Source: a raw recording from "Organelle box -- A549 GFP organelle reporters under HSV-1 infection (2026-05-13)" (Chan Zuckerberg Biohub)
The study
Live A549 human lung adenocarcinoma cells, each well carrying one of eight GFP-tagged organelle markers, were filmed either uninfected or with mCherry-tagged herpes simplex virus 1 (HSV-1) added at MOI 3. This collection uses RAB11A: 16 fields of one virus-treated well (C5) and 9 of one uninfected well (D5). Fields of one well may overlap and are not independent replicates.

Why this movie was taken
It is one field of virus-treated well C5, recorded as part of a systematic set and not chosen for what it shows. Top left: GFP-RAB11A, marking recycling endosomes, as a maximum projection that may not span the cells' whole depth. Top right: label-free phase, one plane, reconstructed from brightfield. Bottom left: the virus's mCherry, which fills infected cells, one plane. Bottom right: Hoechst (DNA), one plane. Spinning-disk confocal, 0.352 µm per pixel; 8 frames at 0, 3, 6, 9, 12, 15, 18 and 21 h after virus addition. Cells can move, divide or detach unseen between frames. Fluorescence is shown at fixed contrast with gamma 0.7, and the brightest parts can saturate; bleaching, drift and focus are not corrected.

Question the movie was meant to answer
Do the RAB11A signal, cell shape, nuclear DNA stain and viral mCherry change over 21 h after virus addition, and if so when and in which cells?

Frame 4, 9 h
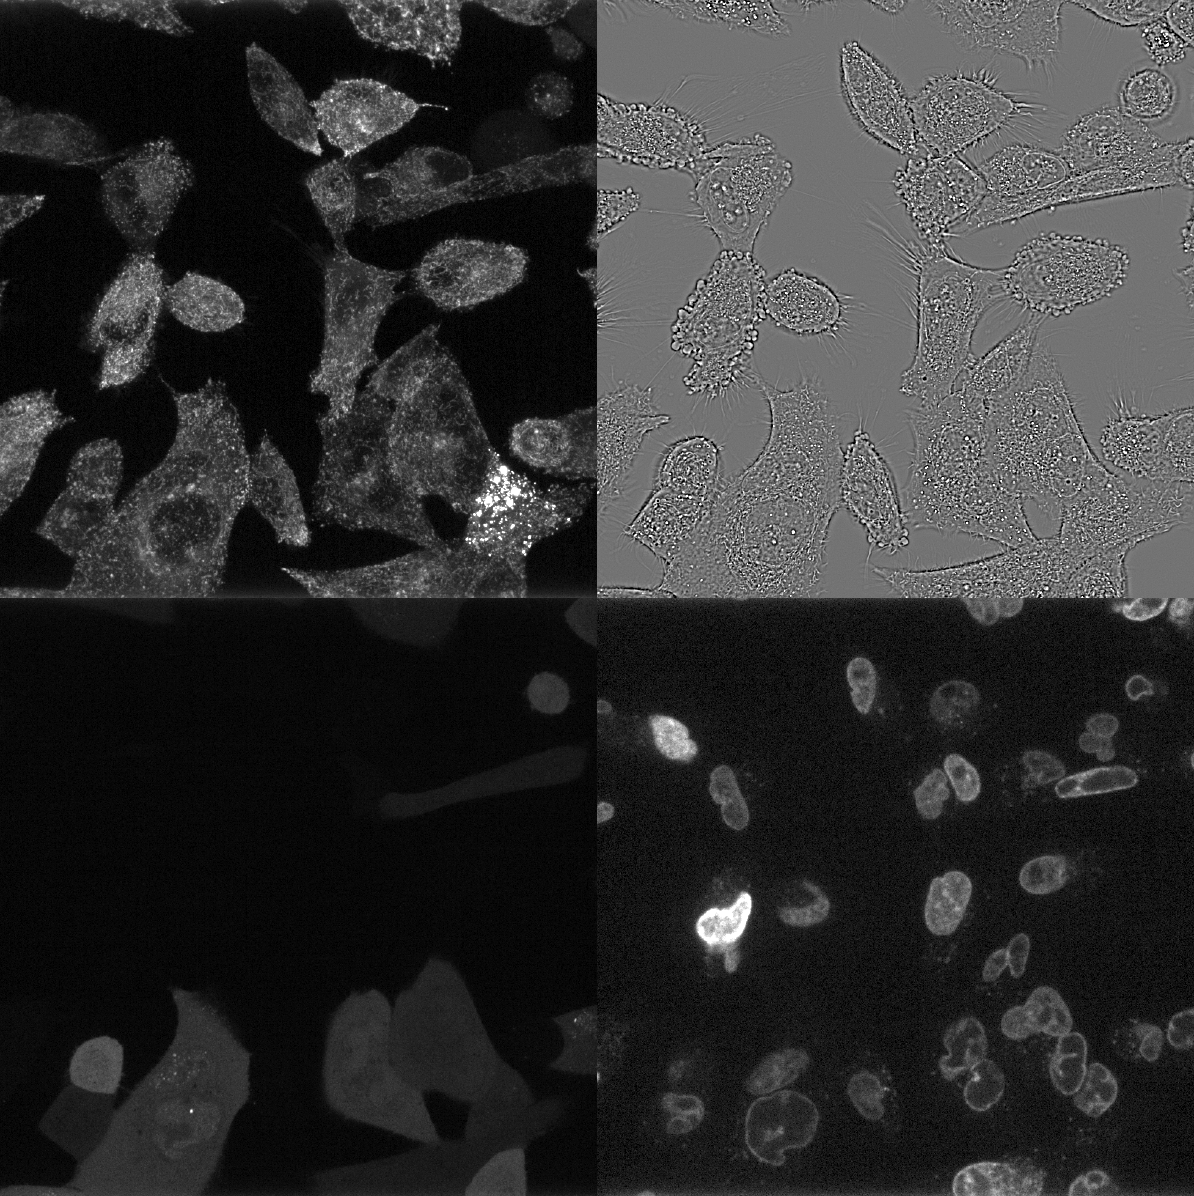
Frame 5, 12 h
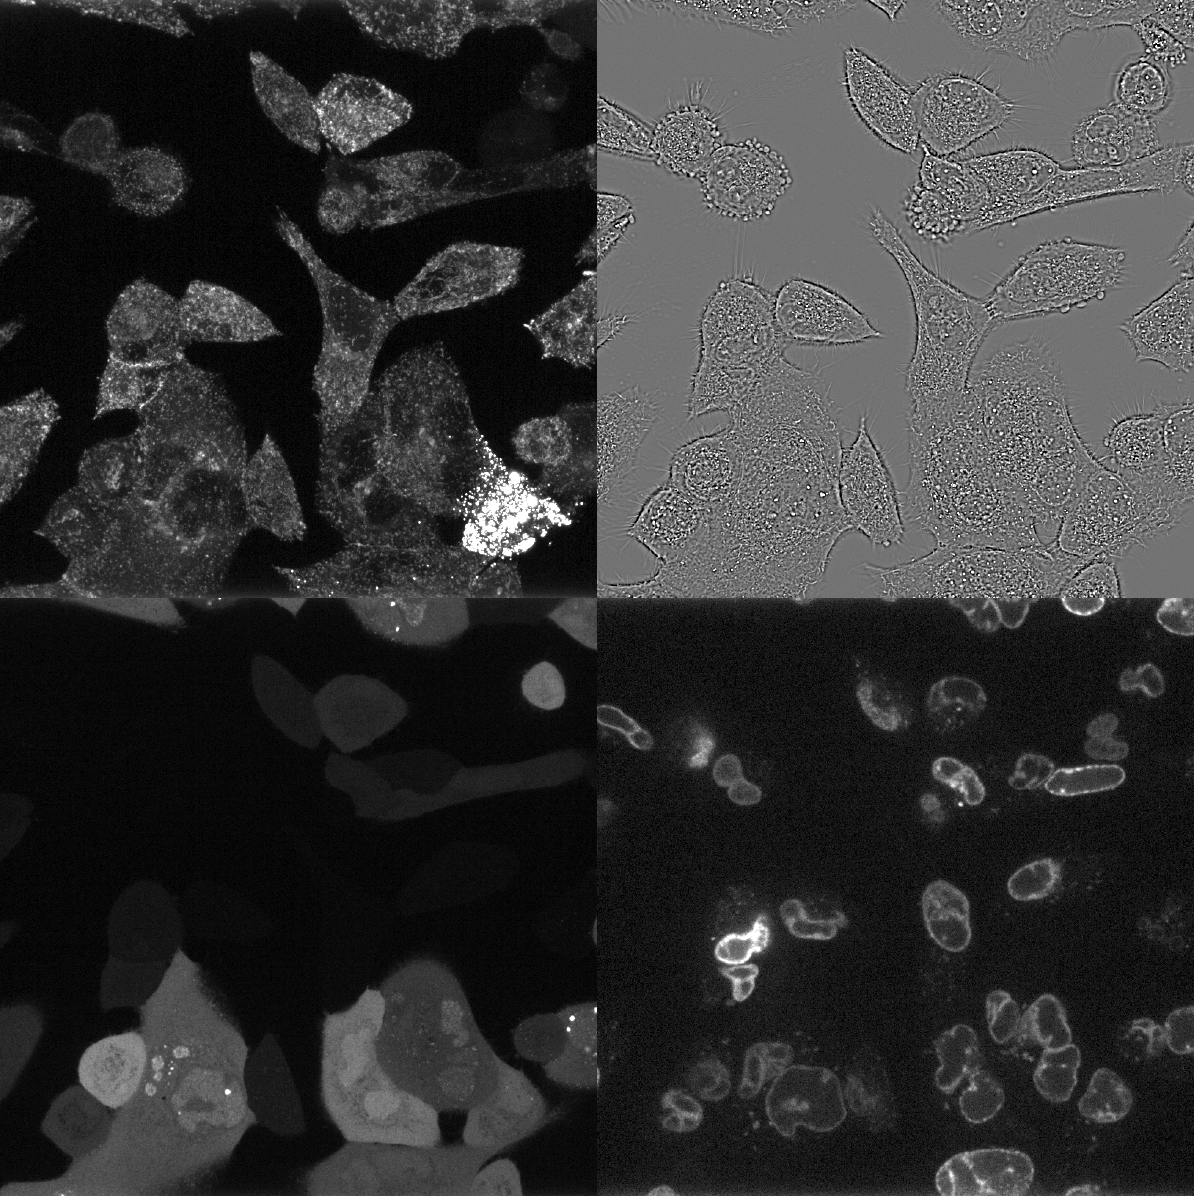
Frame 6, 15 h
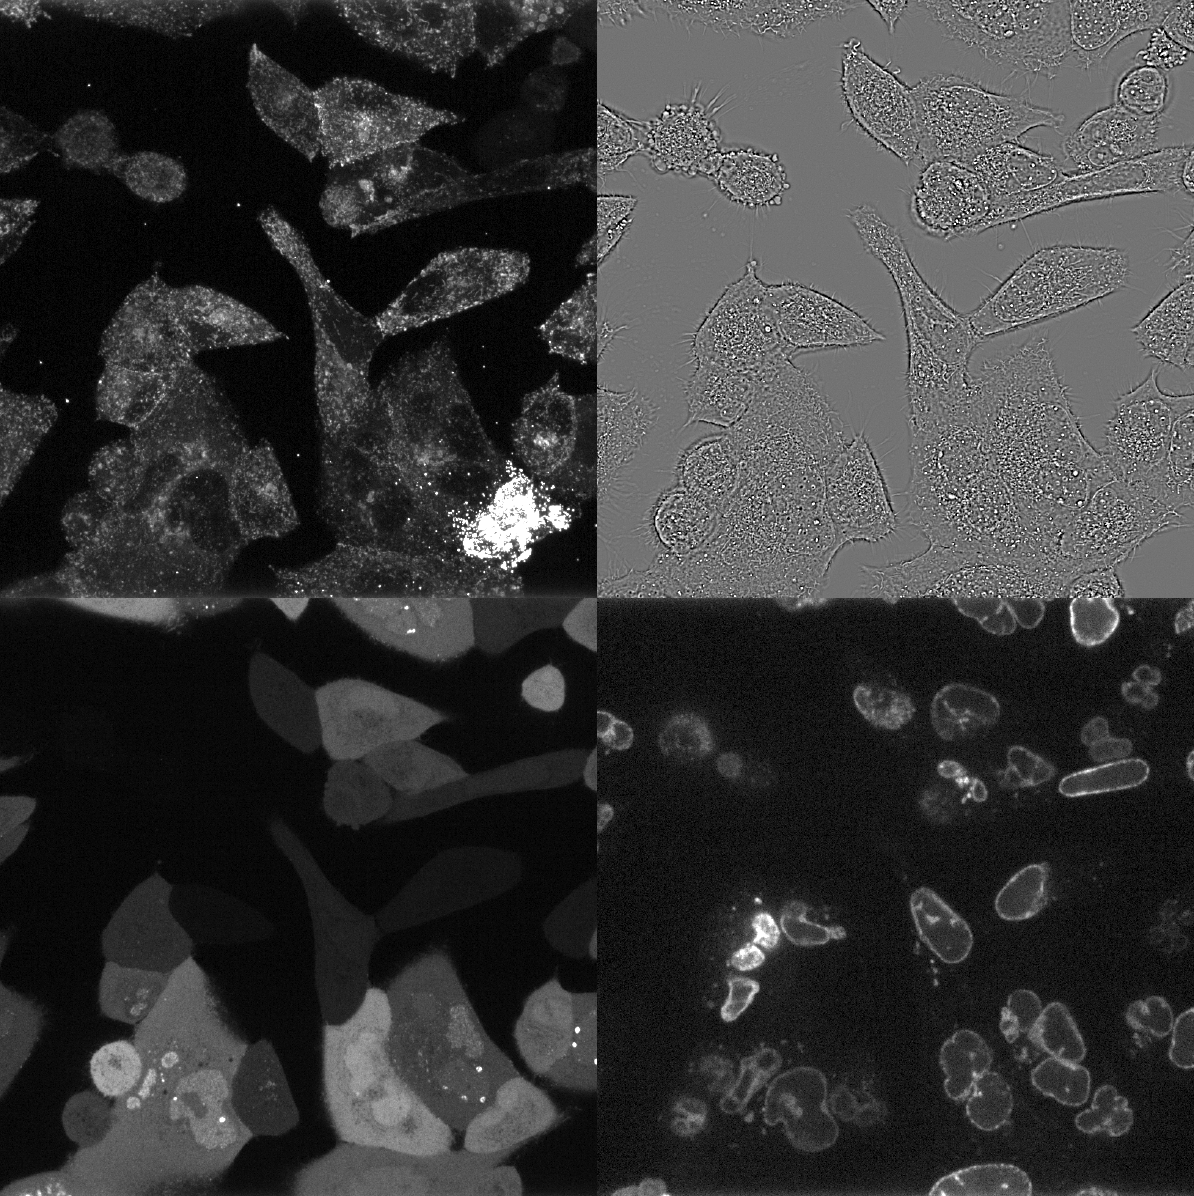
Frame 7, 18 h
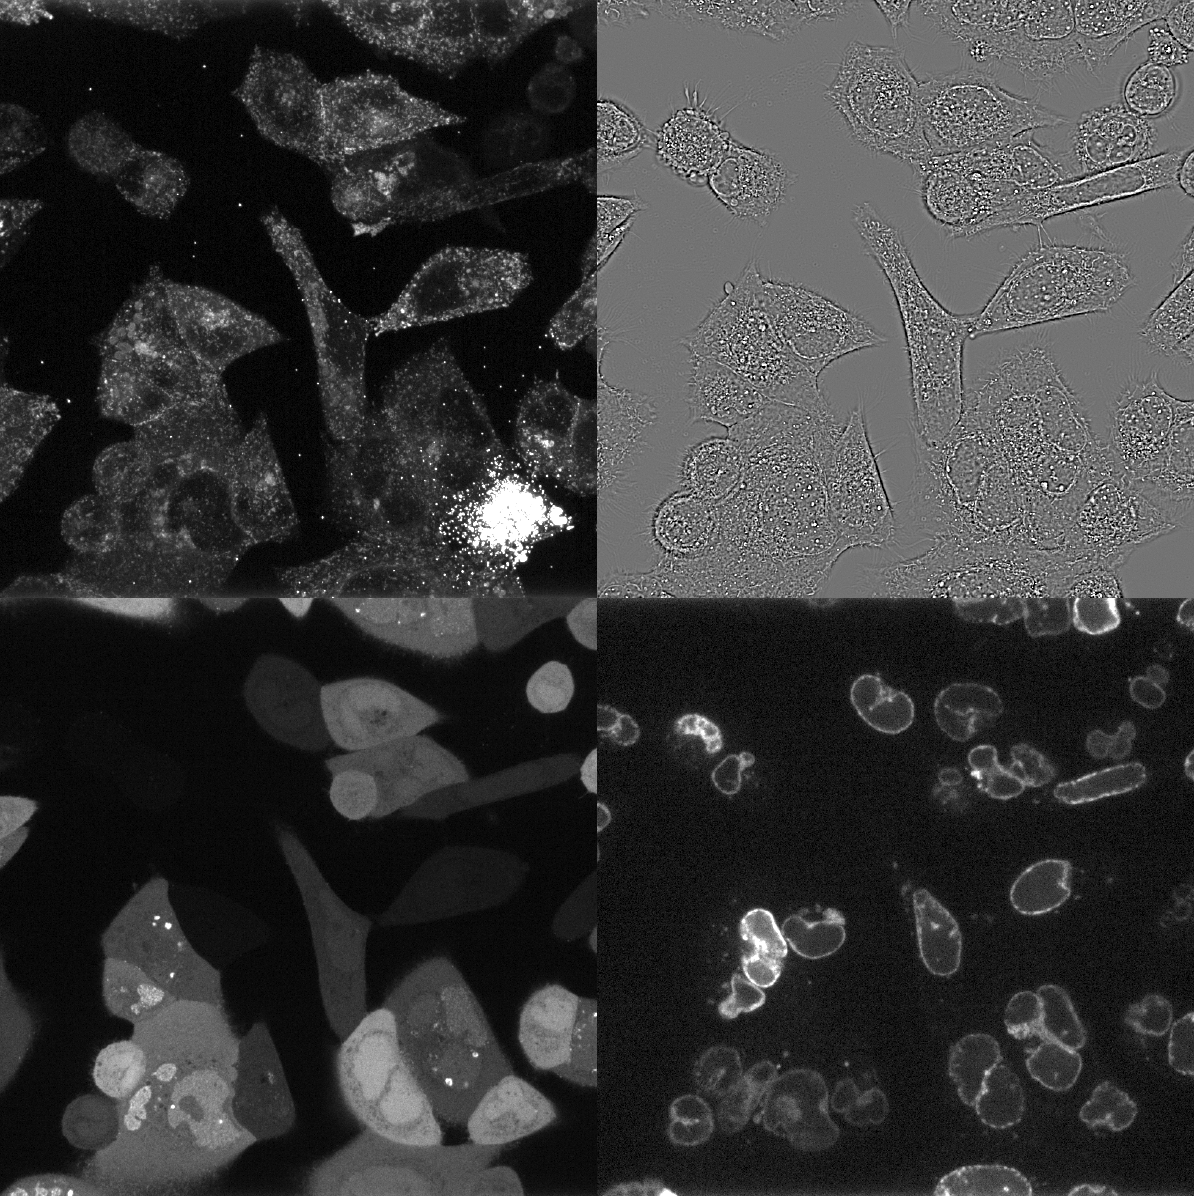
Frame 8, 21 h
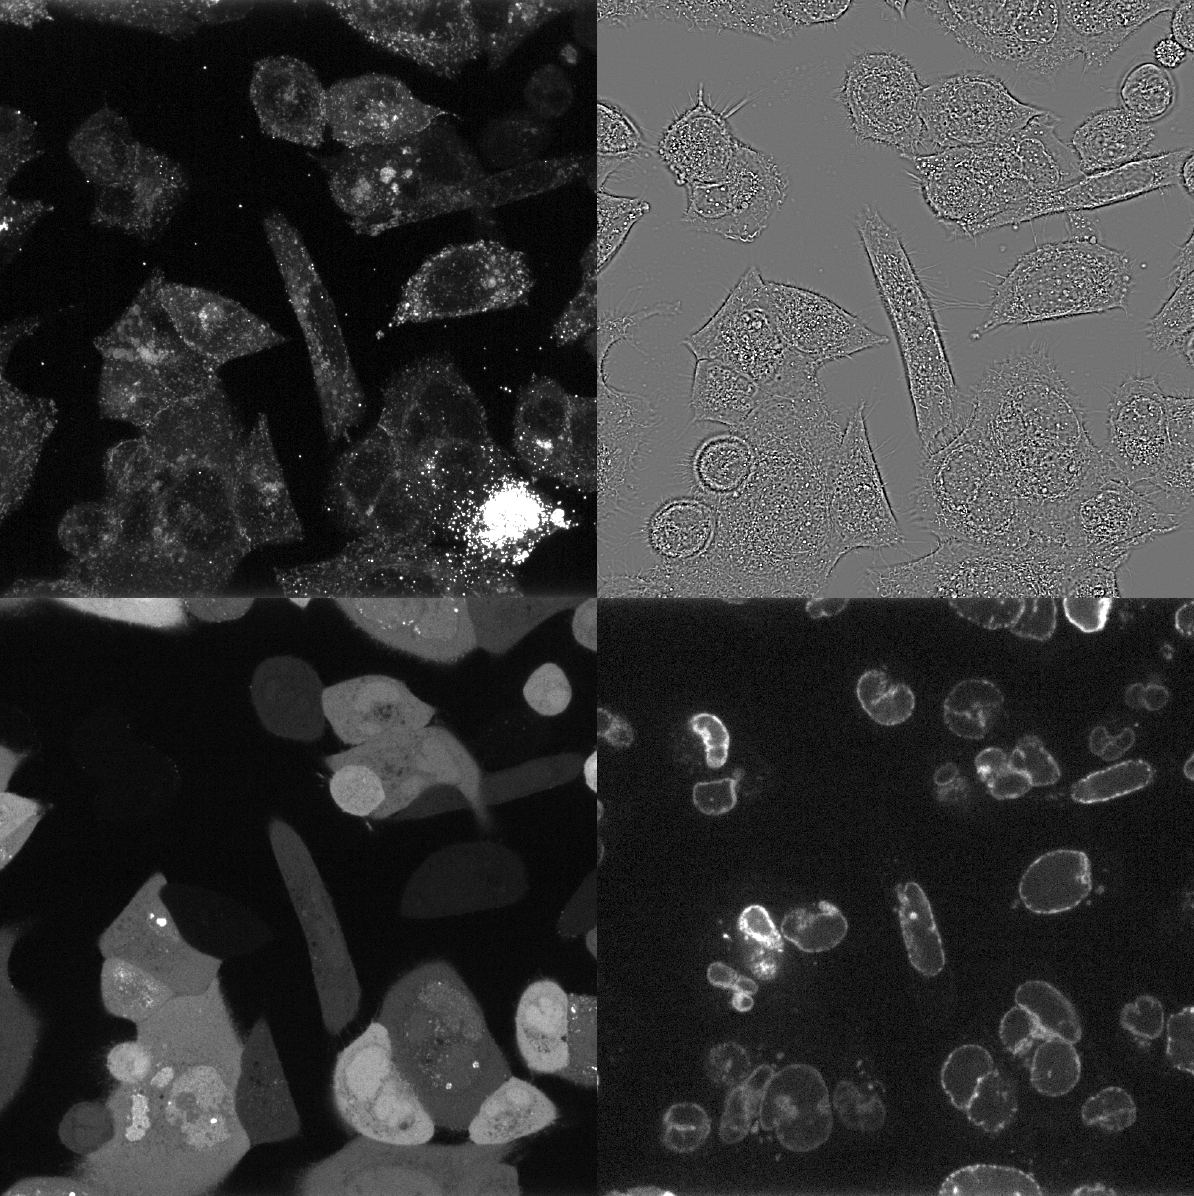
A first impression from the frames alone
One infected cell builds an extreme RAB11A compartment that condenses from separate bodies into a juxtanuclear mass. Seen: the cell holds large RAB11A-bright bodies at 9 h, when its mCherry is still faint. The bodies crowd it at 12 h, pack around a lobed nucleus at 15 h, and form a dense mass with scattered satellites at 18-21 h. Earlier notes put its signal at no less than 2.5 times the 6 h level by 12 h, and equally or more positive neighbours keep fine puncta. Established: HSV-1 envelopment has been linked to Rab11-dependent endocytic membranes. Inference: regathering existing endosomes is not enough. Blocked turnover, a stalled recycling or envelopment compartment, or aggresome-like aggregation of tagged protein could add marker. Onset at faint reporter argues against a simple consequence of high viral expression.

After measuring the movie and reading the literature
One infected cell fills with bright GFP-RAB11A bodies
One of about 148 cells in four herpes-treated fields, and none of about 97 in two uninfected fields, gained very bright bodies carrying a recycling-endosome marker between 6 and 9 hours, and similar dots later appeared around it, but what the bodies are and whether the virus caused them is untested.

This is one cell: 1 of 148 nuclei in four infected fields at 21 h, and 0 of 97 in two uninfected fields. Three tests the interpretation needs could not be run: position in depth, membrane identity and viral cause.

What is seen is strong. At 6 h the region shows fine GFP-RAB11A puncta; at 9 h bright separate bodies; by 12 h they crowd the cell. Saturated pixels in the densest 25 µm window go from 547 to 2858 by 18 h. In the five other movies the highest value is 348. Bleed-through is unlikely, since GFP detail does not follow mCherry or Hoechst. The cell's mCherry, faint at 9 h, later ranks 7th to 10th in its field, so high viral reporter alone does not explain it.

Condensation to a mass beside the nucleus is not supported. In projection the late mass covers 95-97% of the nucleus, about half the bright GFP already overlies the nucleus at 9 h, and the overall spread hardly changes. The late cell is compact, and filling plus display clipping can look like condensation. The projection cannot invent the bodies, but it can make material on top of a cell look internal.

The new observation is around the cell. Bright spots beyond the 12 h GFP footprint rise from 8 at 9 h to 91 at 21 h within 45 µm. Puncta on bare glass become centred on this cell from 15 h (median 86 µm against 154 for random glass at 21 h), with no bias at 9 h. Against this, the rise 30-45 µm away is matched at 2.9% of other sites in the same field, puncta are shared between frames, and controls had too little bare glass. A gradient does not show release: deposited debris would give one too.

I favour accumulation of GFP-RAB11A bodies in an infected cell with later dispersal (about 50%), over deposited debris (25%), and aggregation or over-expression of tagged protein (20%). All three fit one case.

The nearest paper opened shows early endosomes gathering near the nucleus during HSV-1 infection; recycling membranes in HSV-1 envelopment and vesicle shedding by infected cells are known. Only the single-cell extreme is left as not found, within limited open-access searches. The next steps are the raw GFP z-stack and the unseen fields.

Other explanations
1. Debris or vesicles from elsewhere landing on or taken up by this cell, about 25%. For: onset between frames, half of the bright GFP over the nucleus from 9 h, material outside the cell and on glass; the dot gradient fits this too. Many cells retract or are lost from 3 to 9 h (by eye). Against: no comparably bright donor in the field at 6 h; confined to the target area at 9 h; brightness still rising from 9 to 12 h.
2. Aggregated, over-expressed or virus-boosted tagged protein in one unusual cell, about 20%. For: rarity (1 of 148), a saturating excess. Against: many separate round bodies; 6-9 nuclei in the field with more mCherry lack it. The tagging method and promoter are not in the record.
3. Bleed-through, green autofluorescence or an overlapping cell, about 5%. Against: no matching mCherry or Hoechst structure; persistence over five frames. Green-only autofluorescence is not excluded.
The envelopment-compartment reading is untested (no capsid or glycoprotein label). Faint mCherry at onset does not exclude viral expression, because fluorophore maturation and 3 h steps blur timing.

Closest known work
Nearest opened: PMC7948757 (passages): single-cell staging of HSV-1 infection; EEA1/Rab4a early endosomes gather near the nucleus and respread after Golgi fragmentation. Same: infection-timed endosome redistribution. Differs: ordinary behaviour of many cells, not RAB11A, no saturating gain or dots around one cell in the passages read. What is left as new is only that single-cell extreme.
PMC8262985 (passages): recycling membranes used for HSV-1 envelopment; they accumulate and tubulate after CHMP4C loss. Differs: needs siRNA.
PMC4810254 (passages): review citing Hollinshead 2012 (not opened) for Rab5/Rab11-regulated envelopment.
PMC7429491 (passages): Rab11a multivesicular compartments and YFP-Rab11 puncta outside fly cells; no virus.
PMC5923088 (passages): HSV-1-infected cells shed microvesicles taken up by others; no Rab11 passage found.
PMC11915793 (passages): review of HSV-1 particles and vesicles. PMC10374626 (passages): single-cell HSV-1 heterogeneity including A549; no Rab11 hit.
PMC3072527 (abstract only): endosomal adaptor at aggresomes; plausibility of rival 2 only.

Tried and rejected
Bleed-through: high-pass correlation of GFP with mCherry -0.01 to 0.06, Hoechst -0.04 to 0.11. Field-wide brightening: panel-median GFP falls, spots beyond 110 µm fall from 4.4 to 3.1 per 1000 µm2.
Against my reading: the 30-45 µm annulus rises 1.1 to 11.5 per 1000 µm2 (change 9.45), but random sites in this field reach 8.88-10.0, and with the target's 50 µm disc removed from the counts 2.9% of sites equal it and the maximum is 14.7. The first version of that null could include the target's own dots. Maxima in other fields are 2.9-5.7 infected, 2.0 and 6.3 uninfected. Glass puncta are uneven in time (11 at 9 h before any gradient, 0 at 12 h). GFP falls at 21 h.
Discarded: cell-mask areas at 9-15 h (merged); the 9 h nucleus row of a check (two nuclei merged), redone; a script with no output.

